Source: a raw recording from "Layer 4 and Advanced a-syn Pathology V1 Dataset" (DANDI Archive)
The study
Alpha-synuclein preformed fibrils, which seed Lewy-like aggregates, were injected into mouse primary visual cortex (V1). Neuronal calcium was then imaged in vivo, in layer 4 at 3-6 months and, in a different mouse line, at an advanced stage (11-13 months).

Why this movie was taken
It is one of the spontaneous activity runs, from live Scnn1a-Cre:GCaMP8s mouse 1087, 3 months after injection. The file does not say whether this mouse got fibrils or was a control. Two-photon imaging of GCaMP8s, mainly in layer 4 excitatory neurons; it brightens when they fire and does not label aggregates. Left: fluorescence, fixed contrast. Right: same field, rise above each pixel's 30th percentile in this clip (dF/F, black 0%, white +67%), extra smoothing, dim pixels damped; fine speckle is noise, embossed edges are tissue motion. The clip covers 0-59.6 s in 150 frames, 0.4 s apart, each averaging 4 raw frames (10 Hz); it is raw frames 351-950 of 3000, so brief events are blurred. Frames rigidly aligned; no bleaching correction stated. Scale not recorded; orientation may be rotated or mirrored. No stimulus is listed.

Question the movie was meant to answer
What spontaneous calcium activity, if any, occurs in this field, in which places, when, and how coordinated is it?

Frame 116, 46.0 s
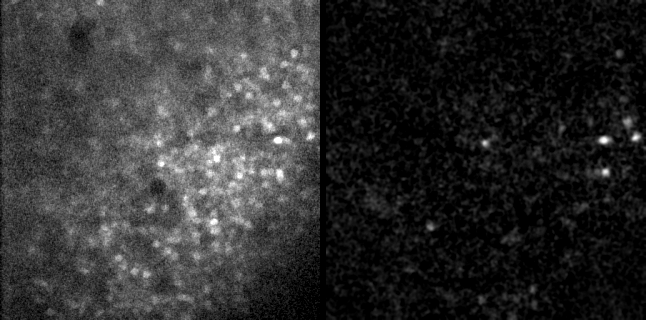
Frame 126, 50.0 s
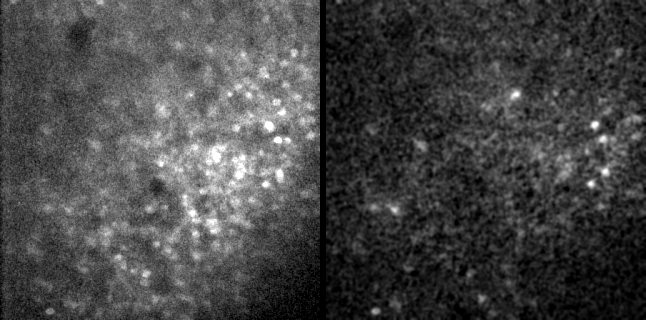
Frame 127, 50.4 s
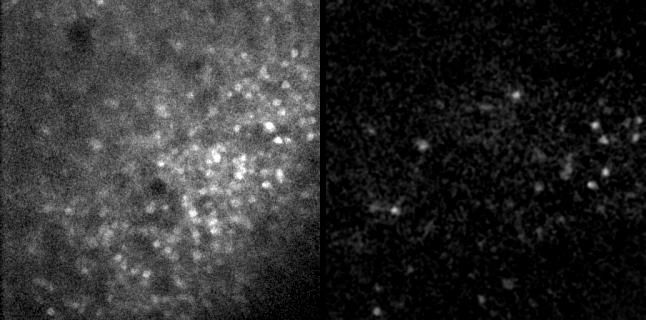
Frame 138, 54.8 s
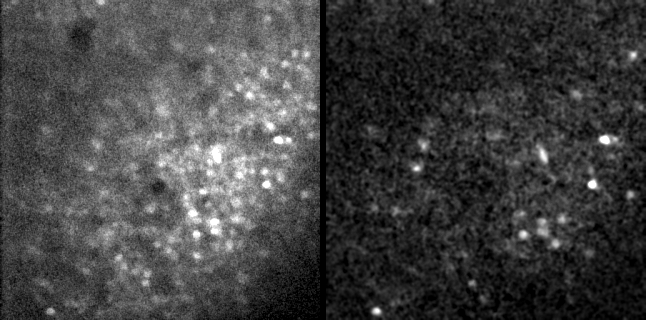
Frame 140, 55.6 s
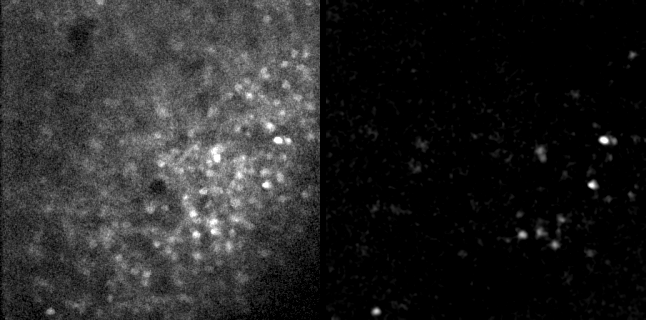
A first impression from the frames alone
Two separated neighbour pairs swap their active member in the same few seconds. At the upper end, one neuron is raised at about 44-50 s. Both it and its neighbour are visible at 52.4 s, and the neighbour dominates at 54.4-55.6 s. On the outer side, one neuron stays raised at about 40.8-50.8 s. It overlaps with its neighbour at 49.2-50.8 s, and only the neighbour is strong by 52.4 s. The neurons that take over were both members of the 22.4 s episode. The two swaps point in different directions across the tissue, so a sideways image shift cannot explain both, and one member of the upper-band pair stays active throughout. Inference: two interleaved groups may replace one another, with neighbours belonging to different groups, perhaps through local inhibition or different inputs. A small axial shift remains the main rival. The notes describe the outer-side handover but treat the upper-end cell without separating the two neighbours.

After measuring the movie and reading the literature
Two neighbour pairs trade activity, no neighbour rule found
In the visual cortex of one mouse with no stimulus listed, two pairs of neighbouring nerve cells handed activity from one cell to the other within a few seconds of each other, but 2 examples among 26 neighbouring pairs are no more than chance placement of co-active cells would give.

In this layer 4 field, recorded with no stimulus listed, single cells and scattered sets of cells stay raised for several seconds at a time. The first reader saw two separated pairs of neighbours change their active member late in the clip. Both exchanges are there. The upper left cell falls from 0.27 to 0.08 dF/F as its neighbour rises from 0.02 to 0.39; the outer pair goes from 0.39 to 0.03 and from 0.07 to 0.51. The cells are separate, stationary bodies.

The image processing is unlikely to have made this. Averaging four raw frames blurs timing within 0.4 s but cannot move signal between bodies, and the exchanges take seconds. Clipping flattens the outer newcomer, whose peak is a lower bound and whose onset at half height may be later than the 49.2 s measured. The baseline-corrected panel was not used for the traces. Quiet tissue and residual shift are the same before and after, though without a z-stack a small focus change is not excluded. The clip is a 60 s excerpt, 600 of 3000 raw frames, so recurrence is untested.

The first limit on the interpretation is power. When I planted joint swaps, the synchrony test clearly found them only when 8 of 14 pairs took part. It cannot exclude a rule confined to a few pairs.

What is supported is co-activity: the two earlier cells vary together (r=0.75), as do the two later ones (r=0.65), and 71 of 1128 cell pairs are this alike, against 22 for shifted traces. Such sets are known in visual cortex (PMC8376248, layer 2/3).

What is not supported is a rule for neighbours. Exchanges occur in 8 of 26 neighbouring and 360 of 1034 distant pairs. Opposite-set neighbours are 3 of 26, with 2.2 expected, and same-set neighbours also 3. Coupling as strong as that of these two pairs arises in 87% of random placements of the same traces. Within-pair correlations are near zero rather than negative, the summed sets are not opposed, and the population does not change unusually at 50-53 s.

Some measurements lean the other way. Strongly coupled neighbour pairs are about twice as frequent as distant ones (5 of 300 against 0.9%), without reaching significance (p=0.13). The strongest coupling is unusual against shifted traces (p=0.01). At some settings neighbours exchanged slightly more than distant cells.

The best reading is ordinary turnover of scattered co-active cells. Its cause, including inhibition, shared input or fibrils, is untested; the injection is not recorded.

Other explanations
1. Local inhibition or competition (about 8%). Needs: negative within-pair correlation, excess neighbour exchange, recurrence; inhibition itself cannot be tested here. Against: within-pair r -0.03 and +0.07; neighbours on average slightly positive (0.13 near, 0.06 far; near above far in 6 of 6 movies, a check, though residual neuropil would push near values up); 3 of 26 neighbour pairs share a set (r 0.52-0.75). For: half of neighbour pairs (13 of 26) are negative, down to -0.52, but distant cells are similar (49%), and at 18-40 px the median is -0.09.

2. Two groups that replace one another through different inputs (about 15%). For: difference traces of the pairs correlate at 0.77 (own shift maximum 0.39, not corrected for selection). Against: summed set signals r=0.02, uncorrelated rather than opposed; population change at 50-53 s (6.1-6.9) is below the null median maximum (7.8), while the 22 s onset scores 8.7; (237,128) was active in both the 22 s episode and 41-50 s; U1/O1 r is only 0.14 in 0-36 s.

3. Focus or sideways shift (about 5%). Against: checks. Not excluded: no z-stack, and image correlation barely responds to imposed blur (0.965 at 1 px); contrast slope does (0.912 against 0.997 observed).

4. Spillover, averaging or clipping (about 2%). Against: separate bodies, partner near baseline.

5. Fibril effect: cannot tell; injection not recorded.

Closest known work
Nearest, opened (passages): PMC8376248, ensembles in mouse V1 layer 2/3 during spontaneous and evoked activity, tested with circular shifts and mapped in space. Same: co-active cell sets during spontaneous activity, some stable, some transient. Differs: layer 2/3, days to weeks; no neighbour exchange in the passages read. New here: only one example of two neighbour exchanges in layer 4, without statistical excess.

PMC8643497, opened (passages): fibril-seeded mice, layer 2/3 somatosensory cortex; raised spontaneous activity and whisking-related correlation, no group difference in stationary correlation. Differs: area, layer, seeding site, no neighbour exchange in the passages read.

PMC10774145: opened but the passage search gave no match, so only the abstract was read. Stimulated V1 ensembles suppress cells beyond 30 micrometres and activate closer similarly tuned ones. Differs: evoked; scale here unknown.

PMC11015011: not opened, abstract only; cells inactivated during visual stimuli. Differs: stimulus-driven.

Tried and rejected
Image shift, quiet-tissue change and spillover were tested and not found. The single-frame blur control raised correlation (0.914 to 0.933), so it cannot detect defocus and is not used as evidence. A population-wide switch at 50-53 s was not found. Swap excess was tested in six movies. The position permutation, label permutation, clipping count and planted-swap control were added on review. The planted control showed that the synchrony test has low power, so my earlier use of it against any neighbour rule is narrowed. Could not be run: remaining raw frames, z-stack, injection status, tracking the same cells in other runs.

